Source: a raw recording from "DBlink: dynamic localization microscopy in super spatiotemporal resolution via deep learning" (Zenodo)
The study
Single-molecule localization microscopy normally needs thousands of frames per image. The authors built DBlink, a neural network that turns a video of blinking single molecules into a super-resolved video, and tested it on simulations, controlled-motion experiments and live cells.

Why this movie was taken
It is one of the live-cell demonstrations, made from data supplied by an earlier study. That study describes a human U2OS cell expressing the endoplasmic reticulum (ER) membrane protein calnexin-mEos3.2, in Tris buffer with 95% D2O, under intense 561 nm light with 405 nm photoconversion; camera frames were 15 ms. White on black is the reconstructed ER. One panel, 125 frames, 0.6 s apart, about 0.7 to 75 s; about 0.025 µm per pixel at 960 by 916 pixels (unverified). No treatment or stimulus is reported. This is network output, not camera data: the network interpolates in space and time, and was trained on simulated filaments, so sheet-like regions may be drawn as fine meshes. Brightness is not concentration; gaps, flicker or fine links may be artefacts. The panel was cropped from a compressed video, with repeated frames removed and the scale bar blacked out.

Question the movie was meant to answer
What do the shape and connections of the ER do over about 75 s, and where, if anywhere, do they change?

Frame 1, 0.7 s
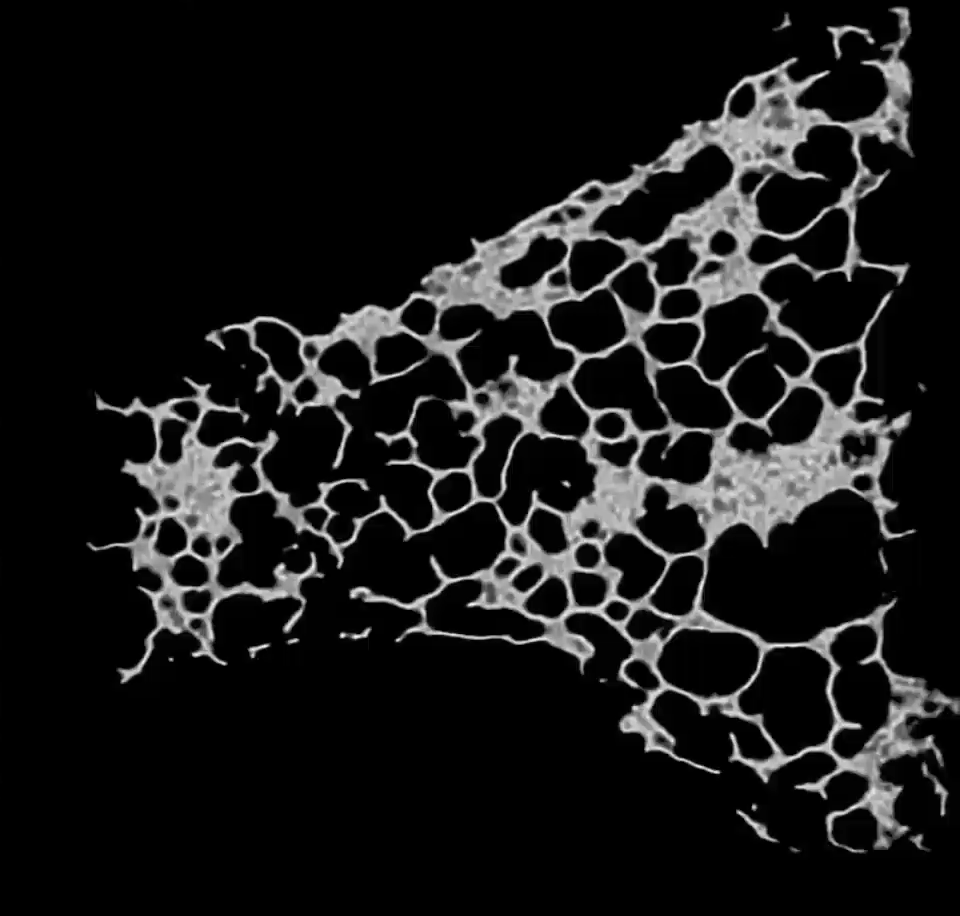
The endoplasmic reticulum (ER) is one continuous membrane compartment, and here calnexin-mEos3.2, a chaperone anchored in that membrane, marks where it runs through a flat part of a U2OS cell. From other work, reticulons and REEPs curve the membrane into tubules, atlastin fuses tubule tips to their neighbours to make three-way junctions, and lunapark helps stabilise those junctions. Motors, growing microtubule tips and moving organelles pull tubules out, while membrane tension shortens them and slides junctions, so the network can turn over within seconds. With no stimulus, the movie asks how much of this remodelling occurs at rest over about 75 s.

At the outset the ER is a well-connected polygonal network: tubules meet mostly at three-way junctions around open cytoplasm, which probably holds unlabelled organelles. Broader patches, such as the large one in the wide part of the cell and another in the narrow end, are sheets or dense tubular matrices; their fine mottling may come from the filament-trained network. The ER also follows the cell's long flank as a dense band. Several tubules end freely inside polygons, making them candidates for growing or retracting tips, but those ends and the broken strands at the margins could also be reconstruction gaps.

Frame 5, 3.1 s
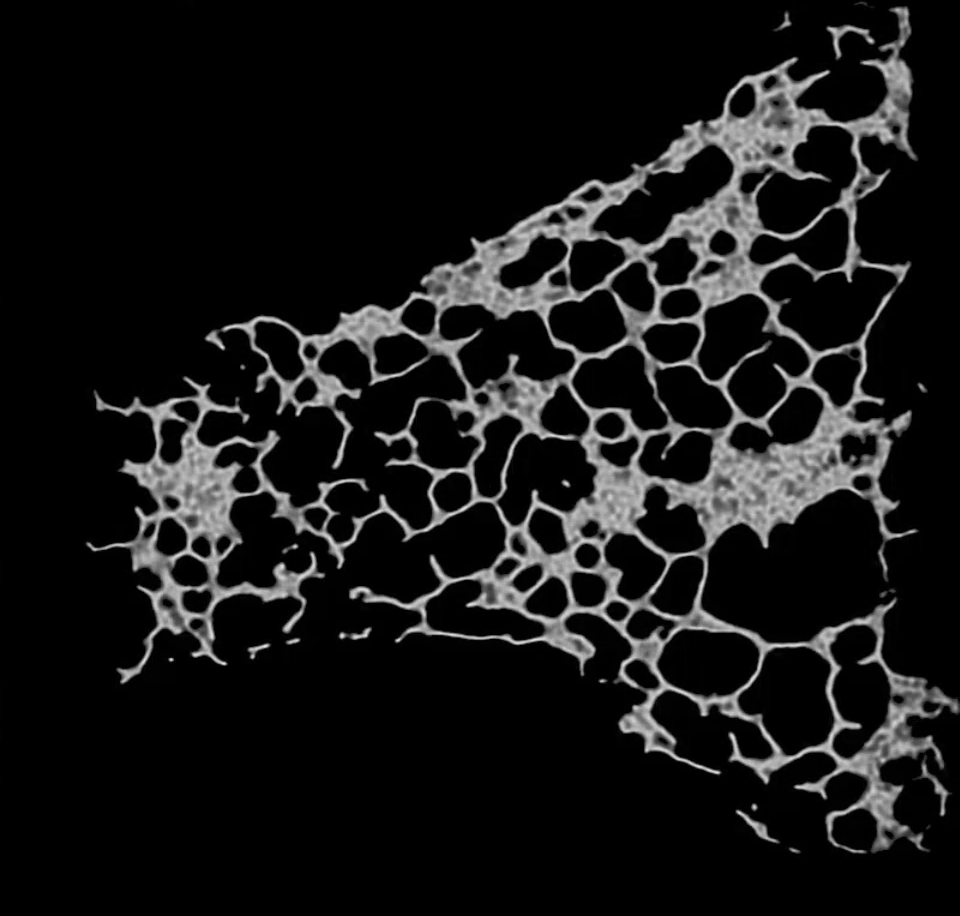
The ER holds its layout over these 2.4 s: tubules, three-way junctions and polygons in the body of the cell keep their positions and connections, and I see no clear fusion, break or junction slide there. The free-ended tubules, including the facing pair that leaves a gap between two polygons beside the large sheet, neither lengthen nor retract noticeably. Their persistence makes momentary flicker less likely, but a stable tip and a consistently missed stretch of tubule still look the same. Probably the forces of motors, membrane tension and junction proteins are near balance here, although slower change would not show in so short a window.

The one possible exception is the far corner of the wide end, where broken strands beside a dense patch now trace more complete loops. Tubules may have joined there, but recovery of previously missed membrane is at least as likely at this poorly sampled margin. The sheets keep their outlines while their mottling becomes more evident, which is not evidence that holes opened in the membrane.

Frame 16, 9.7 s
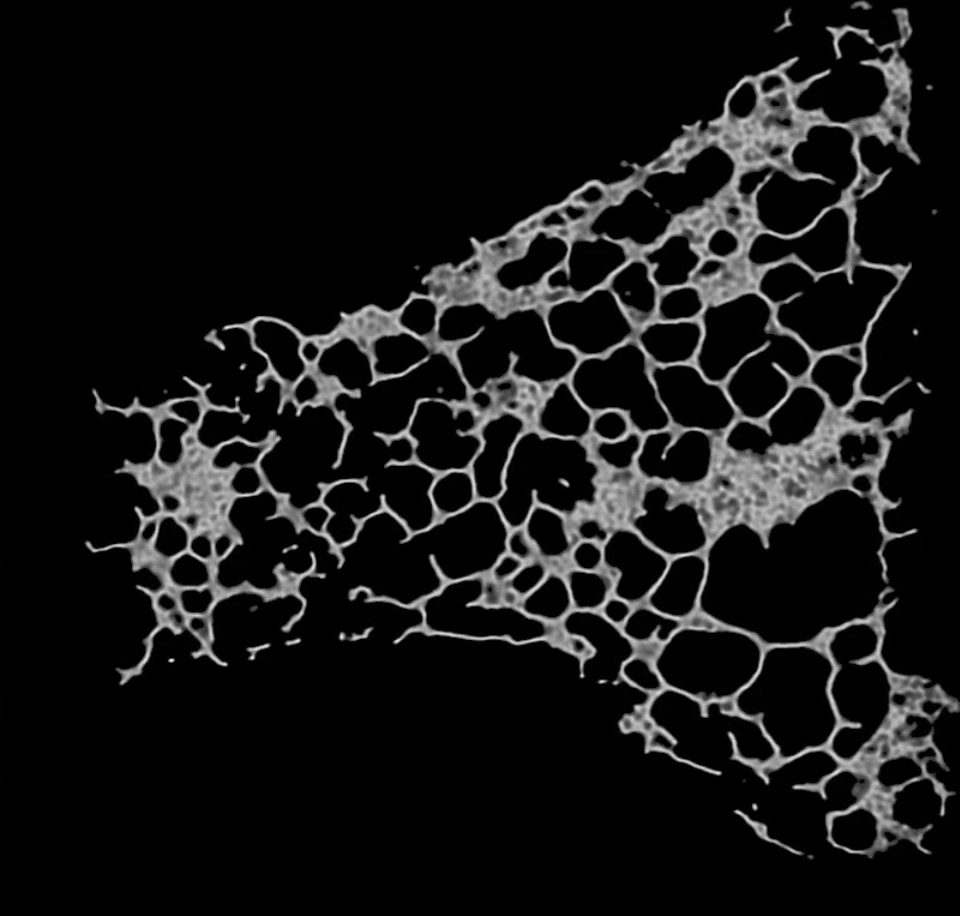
The ER stays close to a standing network for another 6.6 s. Its junctions, polygons and sheet outlines hold their places, and the facing pair of free-ended tubules beside the large sheet still leaves the same gap. This persistence suggests most junctions are under balanced tension, though the network's smoothing over time could hide brief movements.

The most eye-catching candidate for remodelling lies just inside the long flank, where a short spur projected into an elongated polygon. By 9.7 s a thin, beaded strand continues from it toward the opposite sheet, nearly dividing the polygon. A tubule may be growing across, which would end in atlastin-mediated fusion if completed, but the strand is broken and could be existing membrane only now sampled. Two unbroken free ends also lengthen: at the wide end's outer margin, above the large sheet, a short strand gains somewhat under 1 µm, and a spur in the large polygon on the flank side of the facing pair gains about 0.3 µm. Continuous extension from an attached base fits motor-driven growth better than beads do, though recovered signal remains possible. The coarser mottling in the sheets again does not establish holes.

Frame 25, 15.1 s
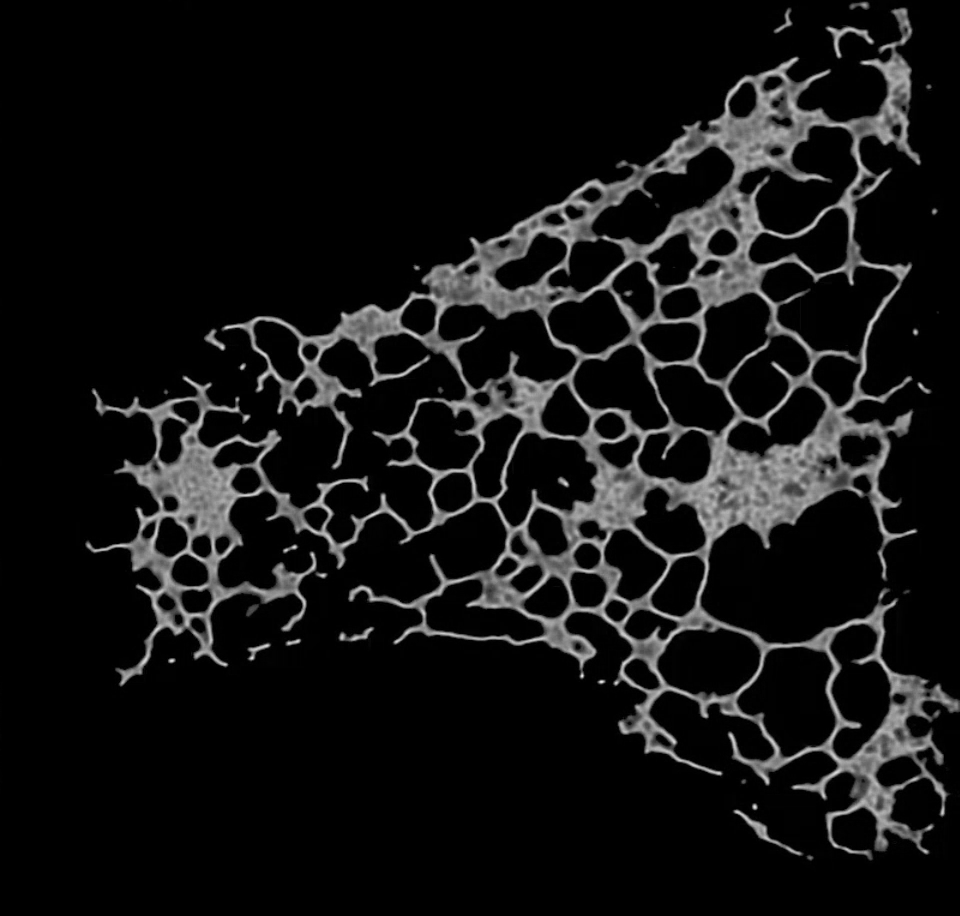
The ER network again stays almost fixed for 5.4 s: tubules, junctions and polygon outlines persist, so there is no sign of widespread junction sliding or tubule turnover.

The strand near the long flank that I offered as the best remodelling candidate now looks weaker. Its beads fade until only the spur and an isolated dot remain, so no crossing tubule formed. A tip could have withdrawn, but intermittent recovery of sparse calnexin signal is the simpler reading.

A slightly better candidate is the longer of the two facing free-ended tubules. Its tip now reaches, or nearly reaches, the tubule bounding its polygon on the flank side, closing a gap of a few hundred nanometres, while its shorter partner still ends freely. Atlastin could fuse such a contact into a three-way junction, but touching or better-sampled membrane would look the same.

Several coarse dark spots in the large and narrow-end sheets have filled in while the outlines held, so they were not lasting openings; this fits reconstruction texture, although fleeting nanoholes remain possible.

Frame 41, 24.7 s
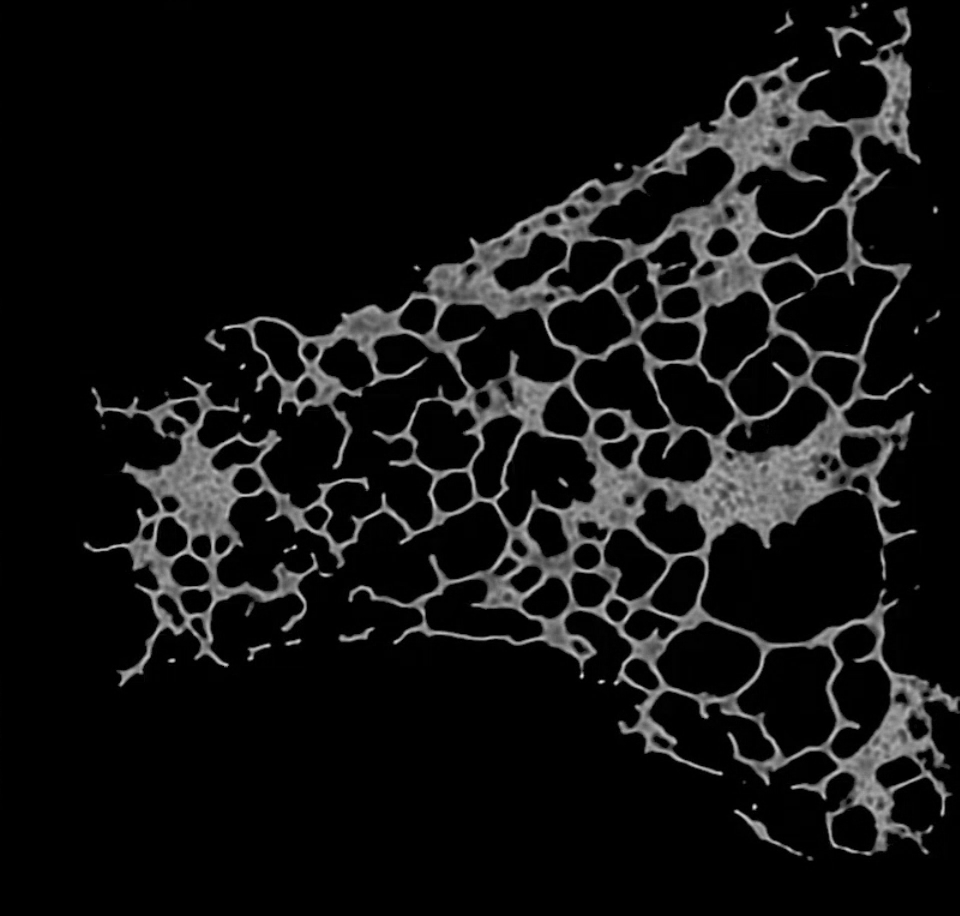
The ER still behaves as a standing network: most junctions, polygons and sheet outlines hold their places over these 9.6 s, so any remodelling is local. The best-supported case is the longer of the two facing tubules: its contact with the tubule bounding its polygon holds through the whole interval and becomes as solid as its neighbours by about 24 s. A persistent, thickening contact is what an atlastin-fused three-way junction would give, although tethered or better-sampled membrane would look the same.

Two strands also appear in neighbouring small polygons on the flank side. In the one beside the patch with a round opening, a dot becomes a short strand that persists and extends as separate pieces across the polygon. In the next polygon, a dot becomes a branch attached to one wall and projecting toward the other. Tubules may be growing there, probably drawn by a motor or microtubule tip, but neither has crossed, and sparse calnexin signal could do the same.

At the outer end of the large sheet, irregular dark mottling gives way to several rounded openings a few hundred nanometres wide, visible for about 5 s. Their persistence makes real fenestration of the sheet edge more plausible than for the earlier fleeting spots, although a network trained on filaments could also draw these loops.

The isolated dot left from the earlier crossing strand near the flank is gone, further weakening that growth event.

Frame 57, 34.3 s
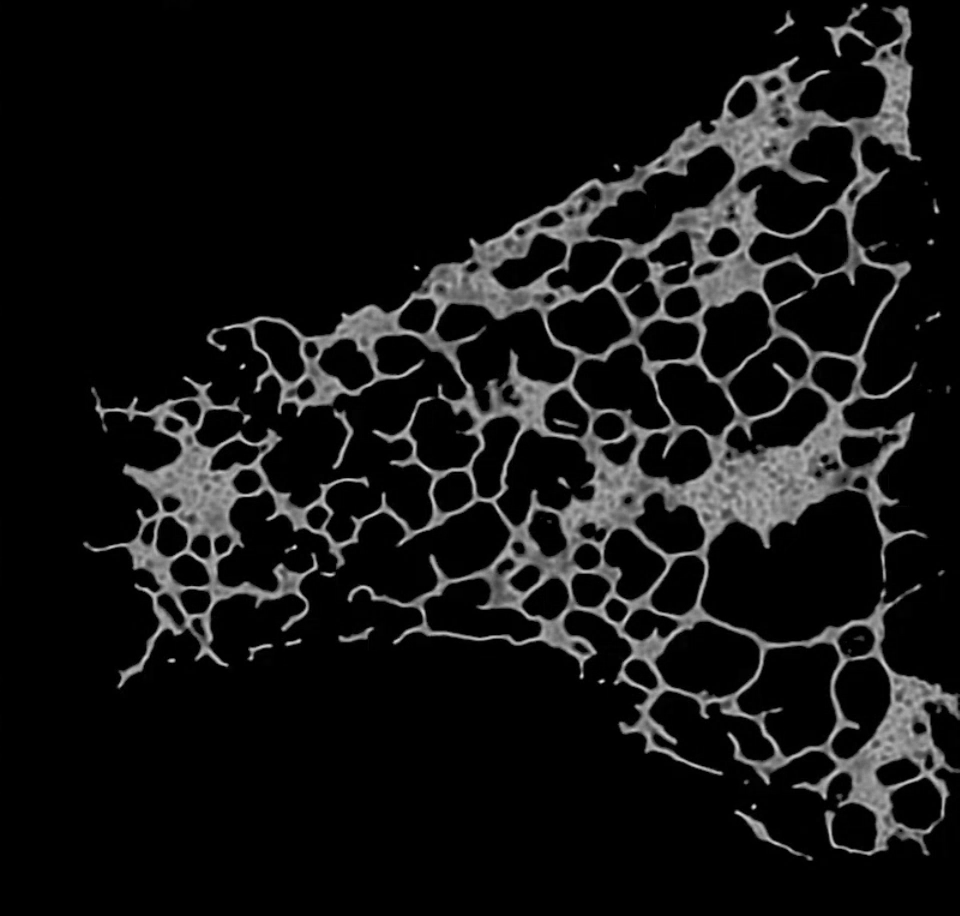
The ER keeps its overall junction layout through another 9.6 s, while a side branch in the wide end begins to grow. It starts as a stub on a curved tubule and lengthens into the polygon by about 0.4 µm, ending freely. Most of that gain, about 0.3 µm, comes within roughly 2 s near 30 s, and the new stretch is at first faint. A motor or microtubule tip could pull a tubule out in such a burst, but improving calnexin sampling could also reveal it suddenly.

Beyond the large void, a tubule attached to one wall since the start bridges to the other at about 28 s and closes off a small polygon. The polygon then shrinks from about 0.64 to 0.5 µm², and a faint spot without a clear attachment appears inside it, so membrane tension may already be drawing its walls together. At the outer margin, separate pieces link into a strand about 1 µm long, which suggests recovered membrane more than an advancing tip.

In the central patch, the rim around two openings fades, leaving finger-like projections. The sheet edge may be opening into tubules, or its thin rim may be undersampled. The large sheet's rounded openings partly fill in, so only a few remain candidates for lasting fenestrations.

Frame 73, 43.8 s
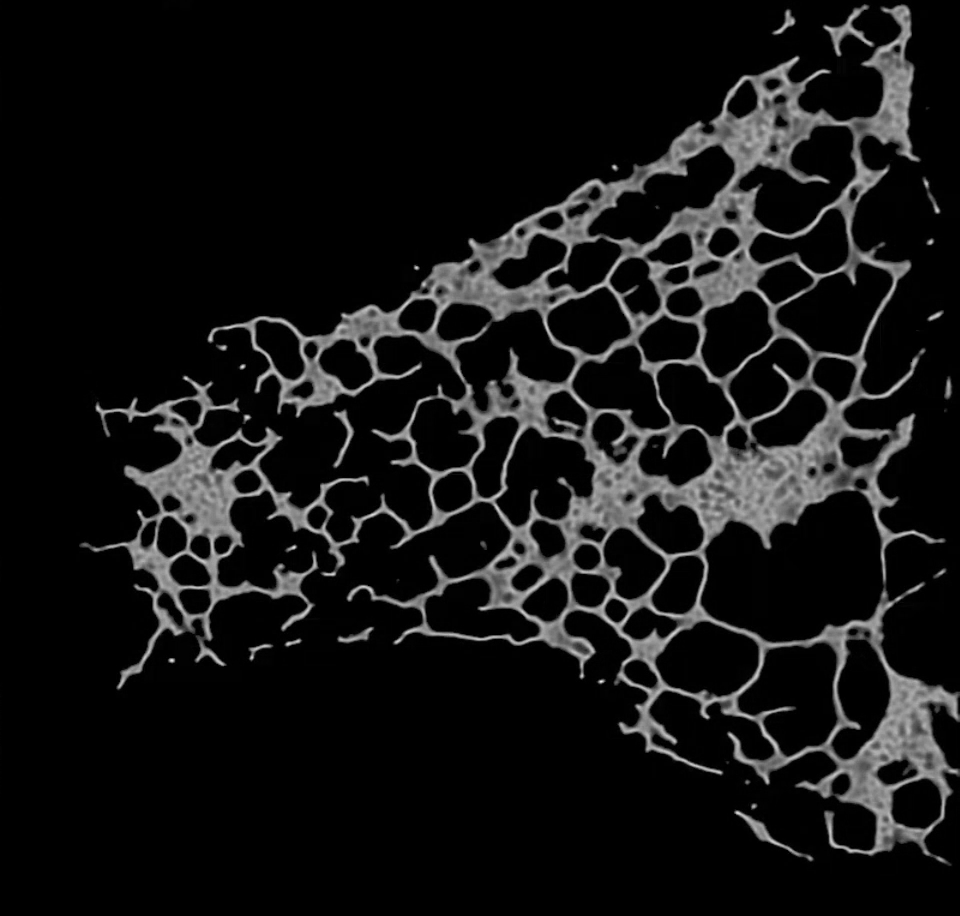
The ER shows its clearest remodelling so far, in two small polygons. The one beyond the large void, closed since about 28 s, keeps shrinking to about 0.4 µm², then its lower tubule lets go of one side at about 37-38 s and the remaining hook shortens by 42 s. The spot inside, by now a short bar, joins the walls, and by 43.8 s only a thicker, finely perforated band remains, with the polygon below extending up to it. This order fits a junction detaching and membrane tension drawing the slack tubule into its neighbour, although poor sampling could mimic the opening.

Beside the main sheet, the tubule separating a small ring from the triangular polygon under it loses its hold at one end at about 42-43 s. It is left as a hook, and the two polygons merge. The triangle had been narrowing as the sheet edge advanced, so its walls were probably being pulled together before the junction gave way.

Elsewhere, the wide-end branch gains about 0.3 µm and stays free-ended. Three tubules complete connections: the strand across the flank-side polygon beside the patch from about 36 s, the spur in the large polygon with a piece reaching from the opposite wall by about 41 s, and a free-ended tubule against the flank band from about 42.6 s, still faintly. All are candidates for atlastin-mediated fusion, but contact or recovered calnexin signal would look the same. The branch in the neighbouring flank-side polygon nearly crossed at 34 s but is now shorter.

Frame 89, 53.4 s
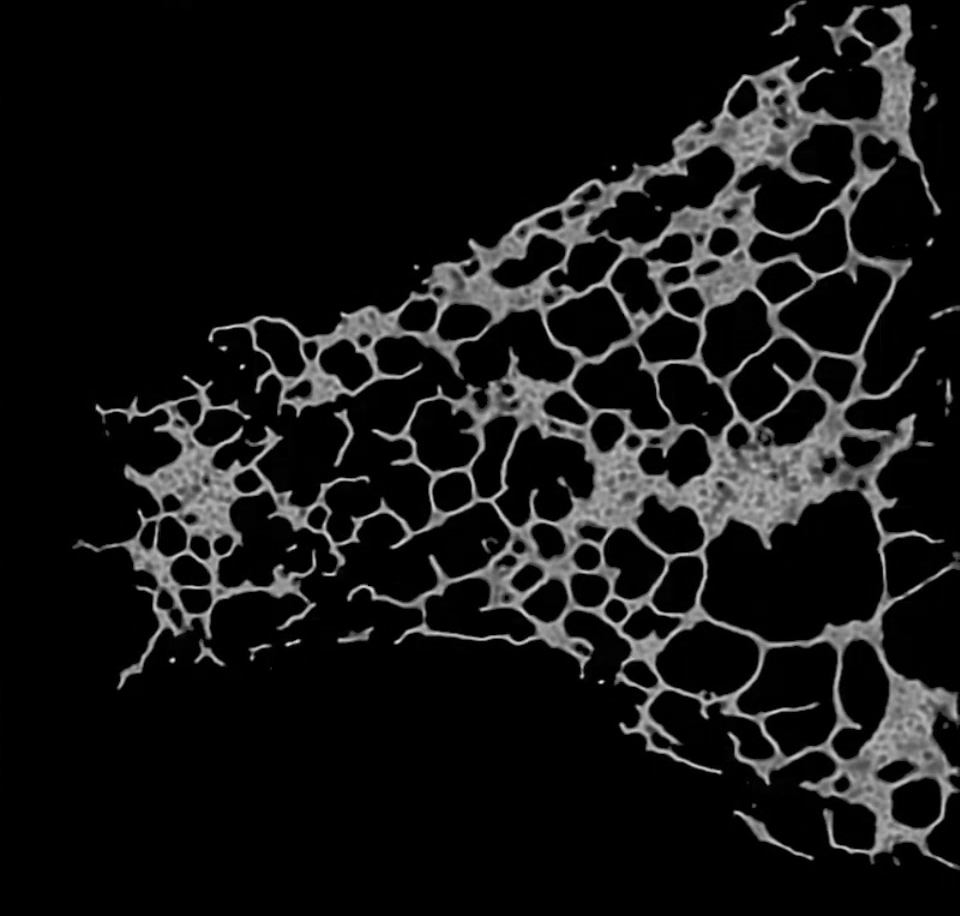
The ER's plainest rearrangement is beside the main sheet, where the tubule that had come loose between the ring and the triangular polygon takes a new hold. By about 46 s its free end meets the sheet edge roughly half a micrometre from the old attachment. The ring ends up about 40% larger, and by 53.4 s sheet has filled most of the triangle. This is what a relocated three-way junction followed by a local advance of sheet would give, and the polygon outlines on either side change consistently. Patchy signal preceded the new contact, so sampling may exaggerate its speed.

The wide-end side branch gains roughly 0.5 µm and still ends freely. Most of the gain is a step of about 0.35 µm between 47.4 and 48.6 s: a faint dot appears ahead of the tip and is then bridged. A burst of pulling by a motor or microtubule tip fits, but so does recovery of a stretch already there.

Where the small polygon collapsed, the perforated band fills in by about 49 s and stays solid, consistent with slack membrane merging into the junction. A link between the flank band and central patch thins and parts by about 52 s, leaving short ends, perhaps by detachment or poor sampling.

On the flank side, the strand that crossed the polygon beside the patch remains continuous, so a lasting junction there is more likely, whereas the branch in the next polygon shortens and disappears. Coarser mottling in the main sheet remains weak evidence for holes.

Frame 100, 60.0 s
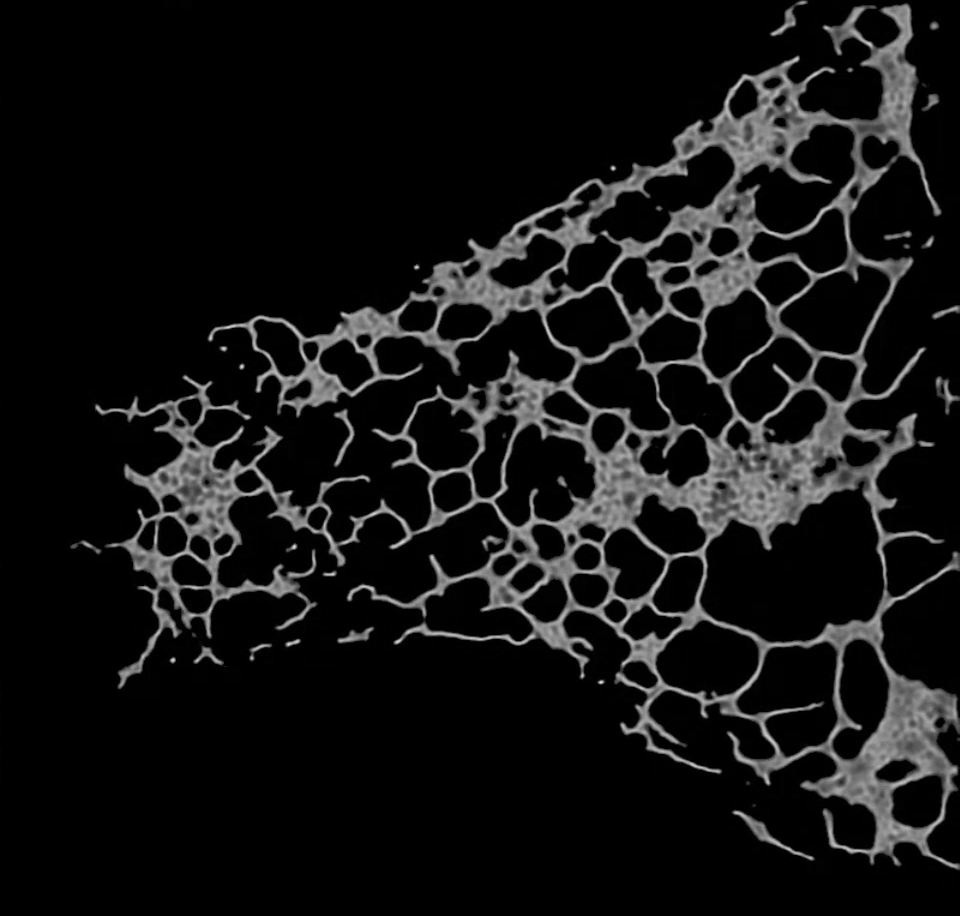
The ER is again mostly standing still, and its clearest change is a lost connection: the thin neck joining the flank band to the neighbouring junction, narrow since early on, gives way at about 56-57 s. Its end beside the flank remains as a loose tip with little gap, so a tubule may have detached at one end, but an already thin neck is also where sparse calnexin signal would fail first. The link between the flank band and central patch stays parted, which makes momentary flicker less likely there.

On the main sheet's flank-side edge, a loop roughly 0.4 µm across opens into a hook by about 56-58 s and leaves only a stub by 60 s. It had taken shape from a detached fleck only since about 47 s, so intermittent sampling beside this increasingly mottled edge explains it at least as well as a tubule being drawn back by membrane tension.

The wide-end side branch gains little and stays free-ended, so its growth has nearly stalled. Its motor or microtubule tip has perhaps let go or paused, yet the tubule is not pulled back.

Near the cluster of small polygons, an isolated curl now appears attached, or nearly attached, to the network, while short detached strands emerge at the wide end's outer margin; both are probably recovered membrane.

